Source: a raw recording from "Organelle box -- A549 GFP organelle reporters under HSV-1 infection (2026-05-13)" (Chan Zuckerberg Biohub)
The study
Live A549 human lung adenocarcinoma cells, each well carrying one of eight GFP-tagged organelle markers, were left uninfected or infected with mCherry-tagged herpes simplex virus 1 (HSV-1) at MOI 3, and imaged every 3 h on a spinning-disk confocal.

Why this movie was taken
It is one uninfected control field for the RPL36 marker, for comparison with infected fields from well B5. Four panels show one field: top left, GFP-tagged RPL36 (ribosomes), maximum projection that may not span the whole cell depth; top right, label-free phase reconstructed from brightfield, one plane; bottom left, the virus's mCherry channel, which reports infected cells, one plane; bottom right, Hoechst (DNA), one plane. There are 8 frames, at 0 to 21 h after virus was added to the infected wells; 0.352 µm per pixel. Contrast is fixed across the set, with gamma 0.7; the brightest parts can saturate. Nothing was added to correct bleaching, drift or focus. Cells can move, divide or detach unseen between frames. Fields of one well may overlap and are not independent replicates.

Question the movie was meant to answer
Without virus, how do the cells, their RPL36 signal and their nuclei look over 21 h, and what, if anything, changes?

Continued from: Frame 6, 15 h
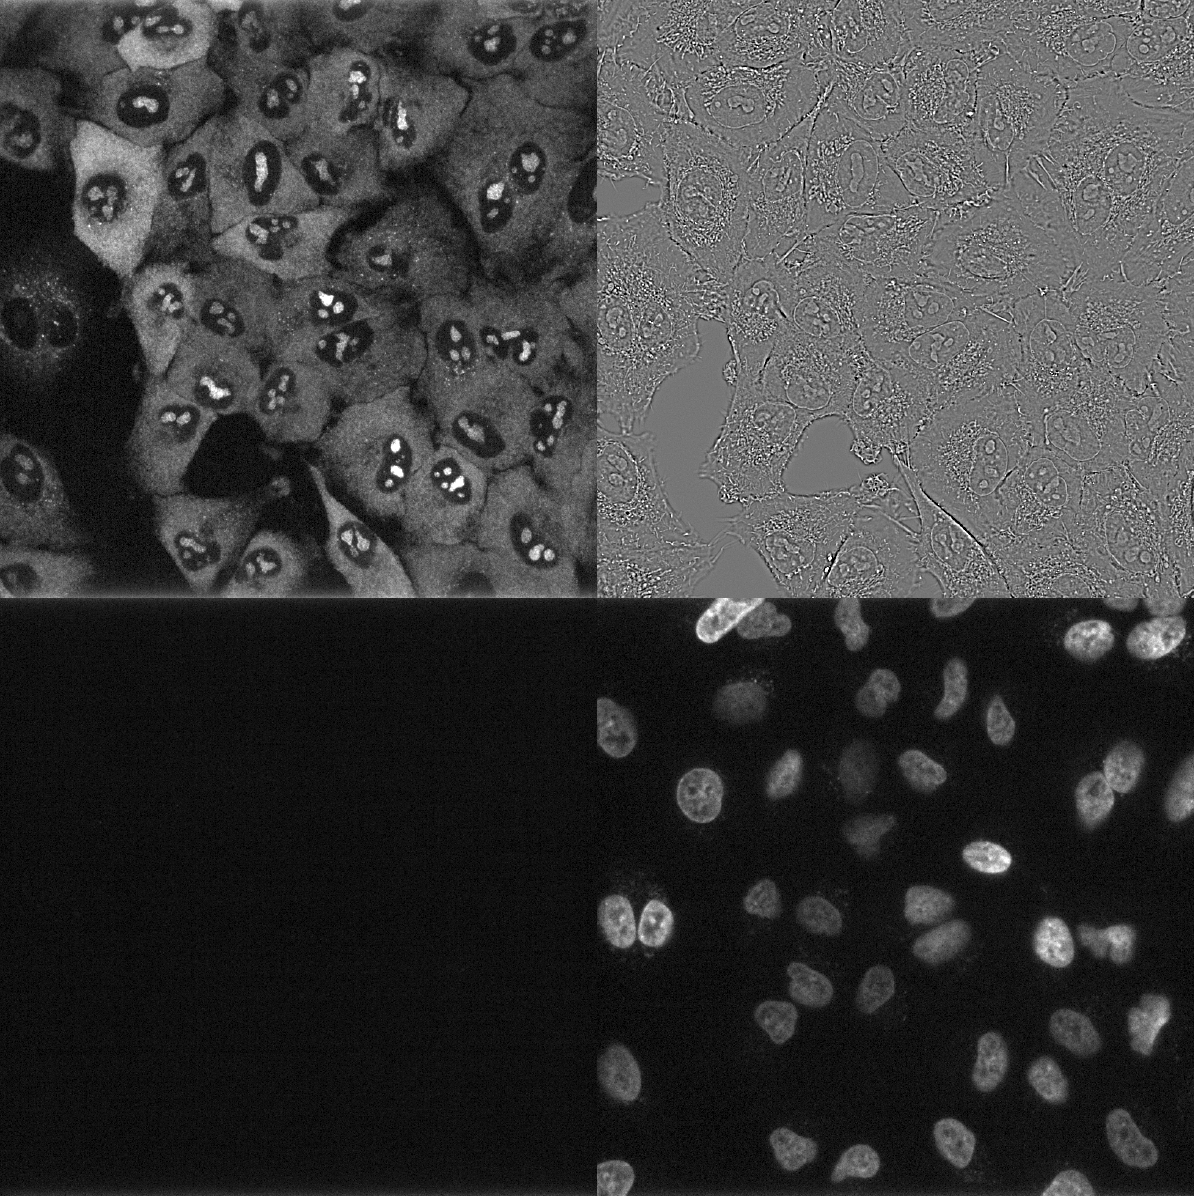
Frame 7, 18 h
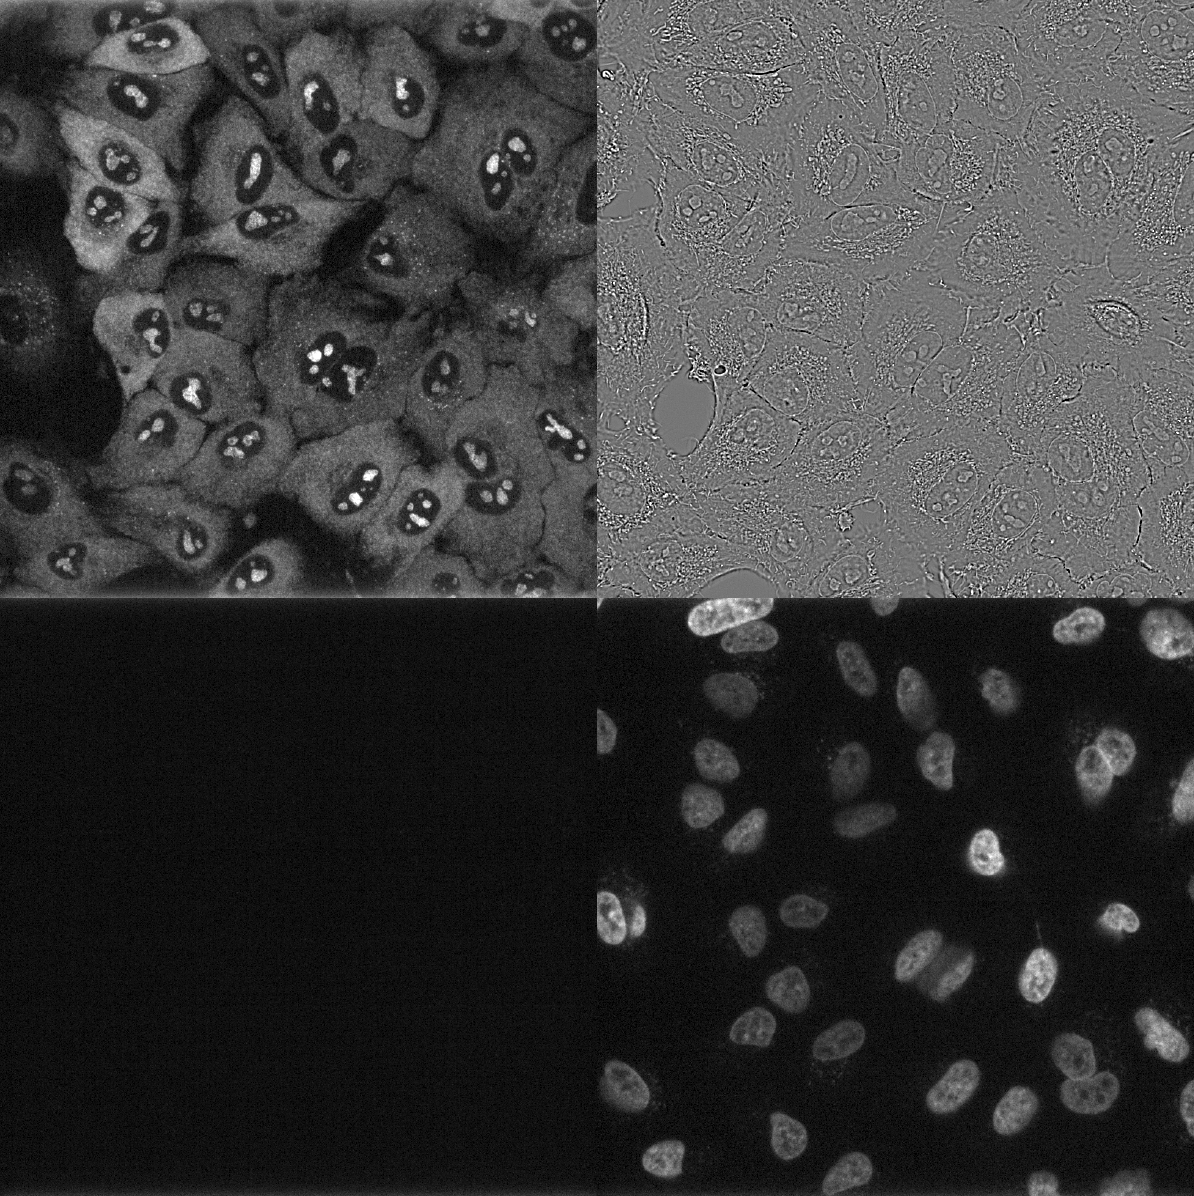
The cells keep dividing and seal the sheet. The brightly marked cell at the left edge of the sheet, with one large round nucleus at 15 h, is replaced by two equally bright neighbours with smaller nuclei. They are probably its daughters: division would pass existing cytoplasmic ribosomes to both, and each again has RPL36-rich nucleoli in dark nucleoplasm. No clear mitotic figure is visible.

The cells around the central gap have spread across it and met, and the larger left gap has narrowed sharply. The stretched, bright cell below is no longer visible and probably migrated out of the field.

At right, one Hoechst-bright nucleus carries a thin DNA-containing thread. It is not one of the irregular pair from 15 h but the oval nucleus beside them, apparently undivided since at least 6 h; if the thread is a chromatin-bridge remnant, it has outlasted an earlier division by many hours. Nearby, one of the irregular pair is now small and folded in a contracted cell that stands out in phase, with blurred RPL36 foci and little dark nucleoplasm. Because its nucleoli were distinct 3 h ago, this is a new change rather than slow rebuilding; contraction, poor focus or early damage could explain it. The viral channel stays dark, so such defects occur without detectable infection.

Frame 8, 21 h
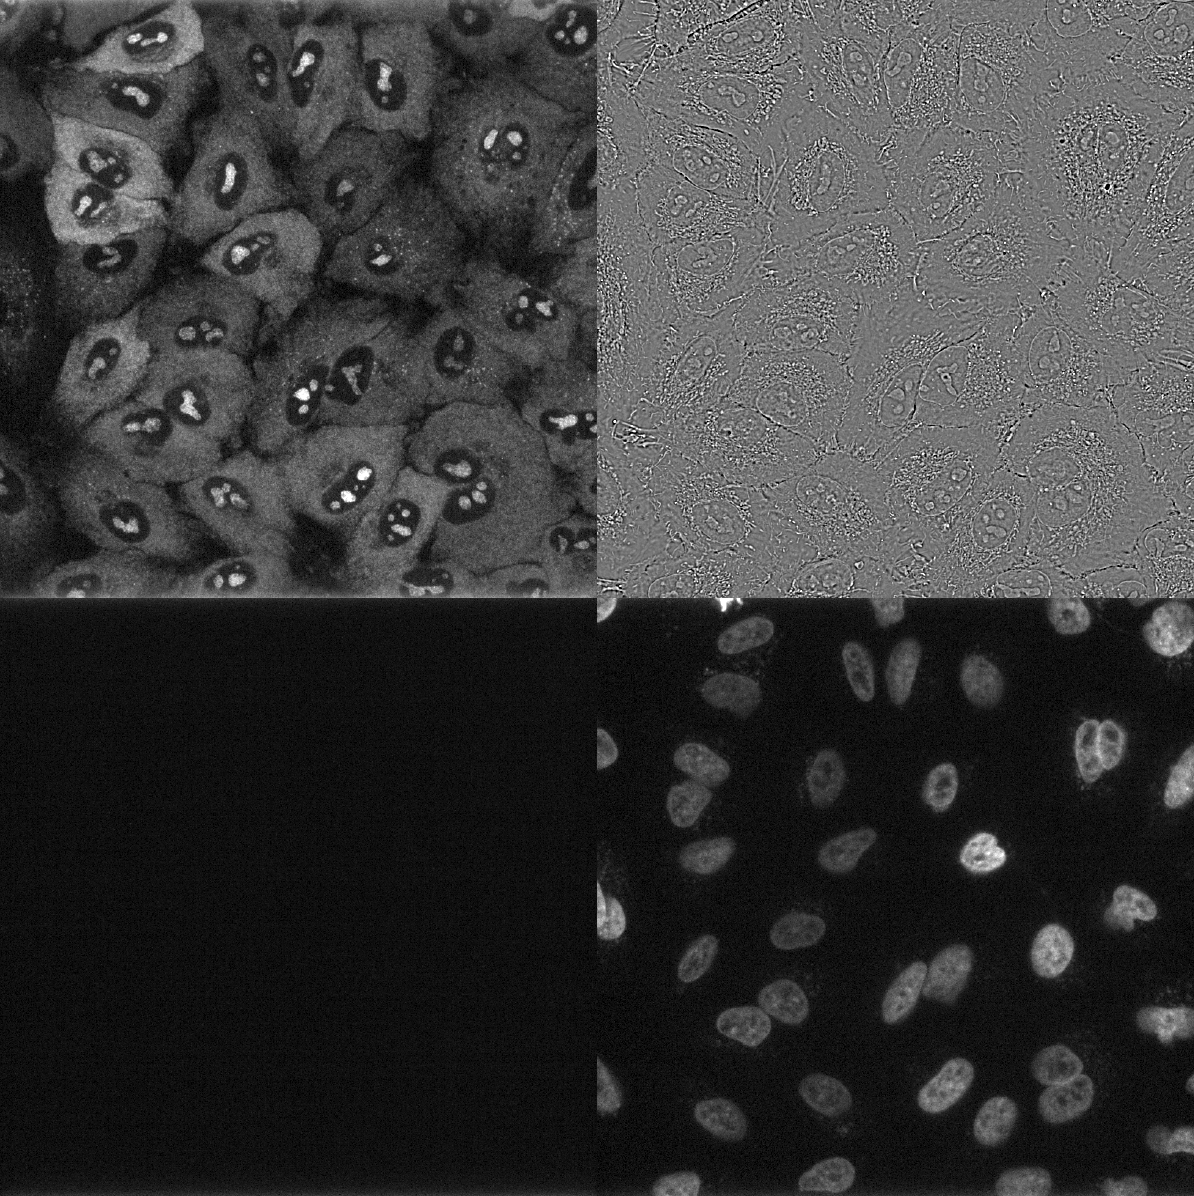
The cells finish closing the sheet while division continues. They have spread into the remaining left and lower gaps, leaving almost no bare substrate in phase; areas still dark in RPL36 are partly occupied by weakly expressing cells. At the top edge, the large Hoechst-bright nucleus is replaced by intensely stained, jagged chromatin, probably condensed chromosomes of a cell entering mitosis from G2, though most lies outside the field and death cannot be excluded.

The small folded nucleus at right has enlarged and again shows RPL36-rich nucleoli in dark nucleoplasm. Since these were also distinct at 15 h, a passing contraction or focus change explains 18 h better than early damage. It remains lobed. Its neighbour's DNA thread is no longer seen as a line; only a faint Hoechst-positive speck lies off that nucleus, so the thread may have broken or left the focal plane. The upper-right paired nuclei still share one apparent cell outline, suggesting a binucleate cell, although a boundary ran between their likely predecessors at 6 h, so overlapping neighbours remain possible.

The viral channel stays dark. Over 21 h, uninfected cells divide, migrate and close gaps; RPL36 repeatedly leaves and rebuilds nucleoli, while interphase cells keep the same cytoplasmic and nucleolar pattern.

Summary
Uninfected A549 cells keep ribosome assembly running in interphase and pause it at each division. RPL36 fills the cytoplasm, where ribosomes translate, and concentrates in nucleoli, where subunits are built, leaving the nucleoplasm dark at roughly a fifth of the cytoplasmic signal. In mitosis (0, 6 and 12 h) the nucleoli and dark compartment disappear and RPL36 becomes nearly uniform, consistent with envelope breakdown and known mitotic shutdown of rRNA synthesis. Probable daughters show both compartments again in the next frame (3, 9 and 15 h), so rebuilding takes less than about 3 h. Nucleoli may then mature more slowly: two pairs have many small foci at 6 h and fewer, larger ones at 9 h.

Nuclei in view rise from roughly 25 to the low 40s, through division plus some migration across the field edge. The cells spread and crawl into open spaces; bare substrate falls from about a quarter of the field to a few percent at 15 h and almost none at 21 h. The viral channel stays dark.

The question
This movie answers it partly. Clearly, uninfected cells stay attached, spread and divide, and interphase cells retain cytoplasmic and nucleolar RPL36 in every frame, though in the weakest cell the nucleolar signal is faint. Frames at 0, 6 and 12 h show mitotic loss of nucleoli; 3, 9 and 15 h show their return; 21 h shows the nearly closed sheet. Nuclei remain mostly smooth ovals, with some lobed, paired or budded without detectable infection. Cytoplasmic RPL36 beside the nuclei dims by about a third over 21 h, and two other uninfected fields of the well fall by a similar amount, so this is ordinary drift that an infection effect must exceed. The summed signal of this field does not fall, which fits spreading and thinning, but expression changes and uncorrected bleaching cannot be separated. With 3 h gaps, lineages and occasional deaths remain uncertain, and one field cannot give rates. Infection effects need well B5.

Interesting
1. Some cells seem to keep two nuclei. The best case is a weakly marked left-edge cell, whose paired nuclei stay together whenever both are in view from 0 to 18 h. The upper-right pair shares one outline at 9–21 h, yet a boundary separated its likely nuclei at 6 h. The lower-right pair at 18–21 h is a new pairing: one nucleus of the 9–12 h pair has separated into its own cell, and the other now lies against a different nucleus, probably the neighbour that had its own boundary at 15 h. Neighbouring cells can be mistaken for a binucleate one (PMC11755469), so failed cytokinesis is moderately likely only at the left edge. Membrane labelling with 5-minute imaging would test it.

2. Lobed nuclei, a bud at 0–3 h and a DNA thread at 18 h suggest segregation errors, either intrinsic to A549 or promoted by Hoechst and illumination; strong light alone can disturb mitosis (PMC10620154). The thread sits on a nucleus apparently undivided since at least 6 h, so a bridge from its own division would have lasted over 12 h. Confidence is low to moderate. Compare unstained, unilluminated wells, and image chromosomes with a histone marker.

3. RPL36 brightness differs strongly between neighbours, and the bright left-edge cell's probable daughters remain equally bright at 18–21 h. Inherited ribosomes or stable tag expression could explain this; confidence is moderate for inheritance, low for differing ribosome content. Track lineages, then compare GFP with untagged ribosomal protein, rRNA and nascent protein synthesis.

